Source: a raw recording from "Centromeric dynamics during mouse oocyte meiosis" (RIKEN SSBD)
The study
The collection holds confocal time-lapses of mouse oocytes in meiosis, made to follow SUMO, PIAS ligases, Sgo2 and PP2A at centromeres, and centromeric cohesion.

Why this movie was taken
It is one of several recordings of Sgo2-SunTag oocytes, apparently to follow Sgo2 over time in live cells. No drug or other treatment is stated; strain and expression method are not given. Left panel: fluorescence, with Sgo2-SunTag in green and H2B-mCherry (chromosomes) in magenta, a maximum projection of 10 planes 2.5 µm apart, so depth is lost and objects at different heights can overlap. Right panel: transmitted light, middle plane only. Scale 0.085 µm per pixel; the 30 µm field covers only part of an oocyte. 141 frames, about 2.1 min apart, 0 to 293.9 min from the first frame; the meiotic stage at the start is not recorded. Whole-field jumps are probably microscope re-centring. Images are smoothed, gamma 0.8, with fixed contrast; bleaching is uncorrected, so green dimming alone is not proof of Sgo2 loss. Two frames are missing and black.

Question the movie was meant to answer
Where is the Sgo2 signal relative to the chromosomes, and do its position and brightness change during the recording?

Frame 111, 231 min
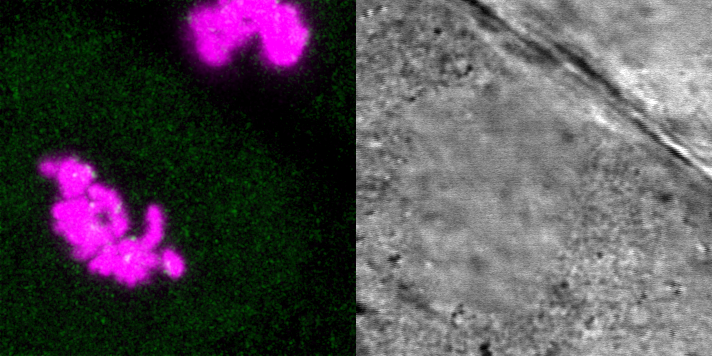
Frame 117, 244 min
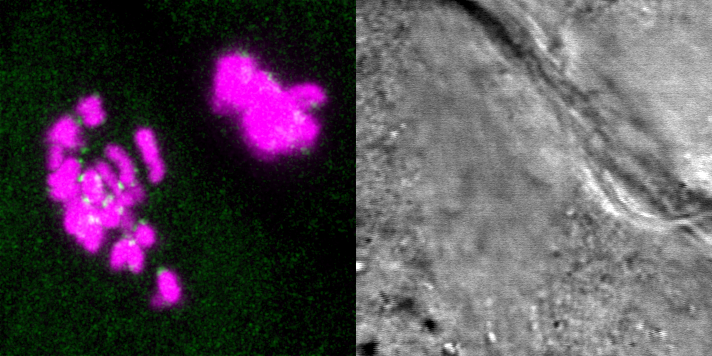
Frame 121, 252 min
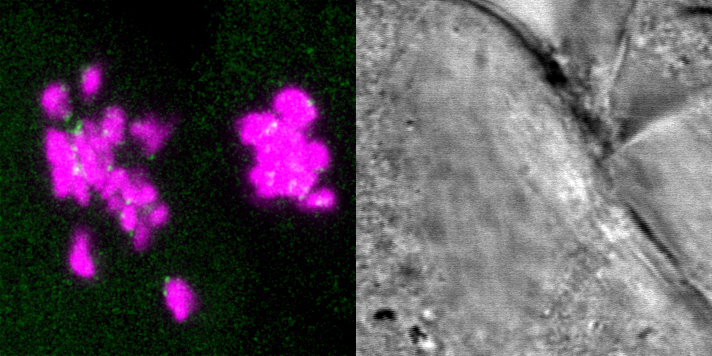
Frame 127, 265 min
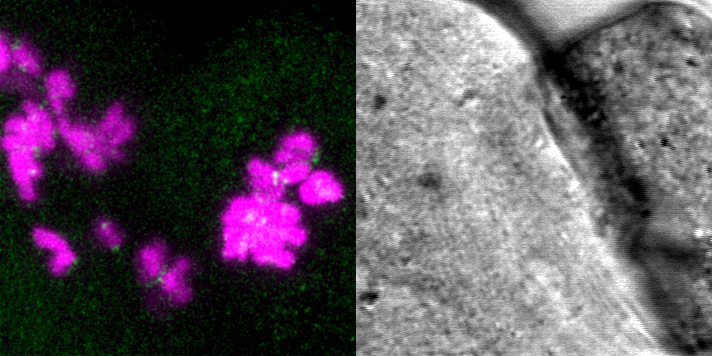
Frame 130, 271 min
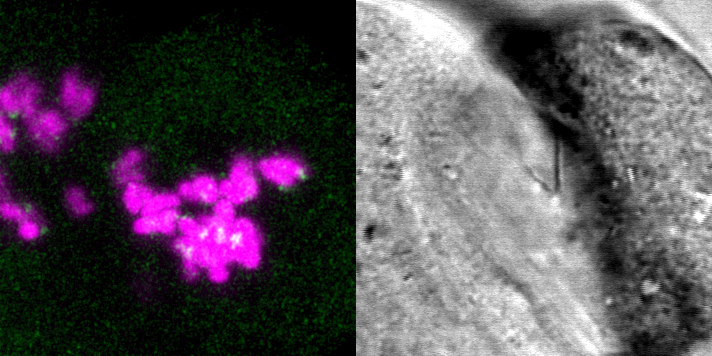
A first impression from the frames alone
Sgo2 specks return to the polar-body clump well before it disperses. Seen: when the polar-body set enters view it is still compact but carries faint Sgo2 specks at 231-235 min, within roughly 10-15 min of their return in the oocyte. The oocyte set is already opening at this time, whereas the polar-body chromosomes individualize only from about 254 min and are distinct by 265 min. Inference: Sgo2 reloading and chromosome dispersal are separable steps. Reloading may be timed similarly in both cells while dispersal lags in the polar body. Specks visible on a dense clump also weaken the idea that dense chromatin alone hid the oocyte's foci at 172-214 min.

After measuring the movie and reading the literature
Sgo2 returns to polar body's still-clumped chromosomes
In one mouse oocyte movie, the cohesion-guarding protein Sgo2 was back on the small discarded cell's chromosomes about 35 minutes or more before their clump opened, but the only other such cell that could be timed showed no such delay.

The timing of Sgo2's return in the polar body, its clump's 3D shape and the cause of any delay could not be tested here. What can be seen is the following.

After meiosis I, Sgo2 disappears from both chromosome sets: by frames 71-74 the polar-body set has only 0-2 background-level specks. The oocyte's set contracts into a clump without foci; foci return at frame 106 (220 min), while it is still one piece.

The polar body is out of view meanwhile. When well seen, from frame 111, it already carries 14 foci where chance predicts one. The same chromatin had none after anaphase with H2B saturated, so the specks are neither noise nor bleed-through.

The clump's compactness is partly a trap of projection and display. Until frame 118 the polar body is blurred and overexposed, and blurring the oocyte's opening set makes its outline look similar, though about twice as large (saturation not matched). In focus at frames 121-123 it is still compact, with 14-15 foci, and it opens at about frames 127-131. The oocyte opened about 13 min after clear foci; this polar body took at least about 35 min. An edge-on view could still produce part of this. Moreover, specks on a clump of this size are ordinary: the oocyte's hull was the same, 55 µm², when its own foci were returning.

Across movies the count is mixed. Clear foci precede marked opening in 3 of 5 sets. In L10's oocyte and in what appears to be L25's polar body the hull passes 80 µm² one frame before clear foci. In all 4 sets with visible onset some loosening had already begun. Higher background in L10 and L25 may delay detection there. So the long polar-body delay stands at 1 of 2 timed polar bodies, and separability of loading and dispersal is about even odds. Crowding or poor condition of this cell would explain the delay as well as a cell-cycle difference.

The reader's side argument is sound in this movie: foci are detectable on compact clumps in both cells, so dense chromatin alone does not explain their absence from the oocyte at 183-218 min.

The record has no text and the source paper was not found. The nearest paper opened, PMC8629431, follows SGOL2 from metaphase I to meiosis II without polar-body timing in the passages read. What is left as new is Sgo2 return in polar bodies and one late-opening case. Deciding it needs stacks holding both cells from telophase, unsaturated H2B and a centromere marker.

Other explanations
(a) Long lag mainly optical: defocus, H2B saturation or an edge-on projection hides opening. For: blur test, edge widths, mottled left lobe at frames 110-112. Against: small footprint; in-focus compactness at frames 121-123. About 0.35.
(b) Noise or H2B bleed-through. Against: the same set has no foci after anaphase though H2B is saturated. Under 0.03.
(c) Sgo2 retained, never lost. Against: background-level counts at frames 71-74. About 0.03.
(d) Loading and dispersal are coupled. For: L10 and L25 within 1 frame; early loosening before foci in 4 of 4 sets. Against: the interval of at least 35 min here. About 0.35.
(e) A moribund, crowded or squeezed polar body disperses late, without a cell-cycle difference. Compatible with the data; untested, so not ranked.
These overlap and do not sum to 1.

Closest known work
Nearest opened: PMC8629431 (Dev Cell 2021; passages read): SGOL2 by 3D-SIM, maximal next to co-oriented kinetochores from metaphase I to telophase I, higher in pericentromeric chromatin only in meiosis II. Same: SGOL2 distribution changes across the I-II transition. Differs: reports SGOL2 present to telophase I, whereas foci vanish here after anaphase; no polar body timing in the passages read.
PMC8013787 (EMBO J 2021; passages read): live mNeonGreen-Sgol2 between sister kinetochores in metaphase II. Same: Sgo2 present in meiosis II. Differs: no reloading time or polar body in the passages read.
PMC12436617 and PMC5612927, passages read: Sgo2 in cohesin protection and the kinases that localise it; no polar body Sgo2 timing there.
PMC8786303 (Ki-67 review; not opened, abstract): chromosome individualisation in mitosis.
Left as new: Sgo2 foci returning in a polar body (seen in 2 movies, L25 and this one, with weaker evidence in L3), and one polar body that stays clumped with foci for about 35 min.

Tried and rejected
Solidity and saturated-piece counts as compaction indices: distorted by blur and saturation, so radius of gyration and hull area were preferred. The merged jump in the polar-body series at frame 128 (hull 115) was rejected because oocyte chromosomes beside the set were included; components were separated. Comparing focus brightness between the two cells was rejected because focus changes between them. Not possible: plane-by-plane counts (only projections) and polar-body onset (out of view at frames 75-106). Not run: a blur test matched in saturated fraction, and a background-matched foci threshold across movies.

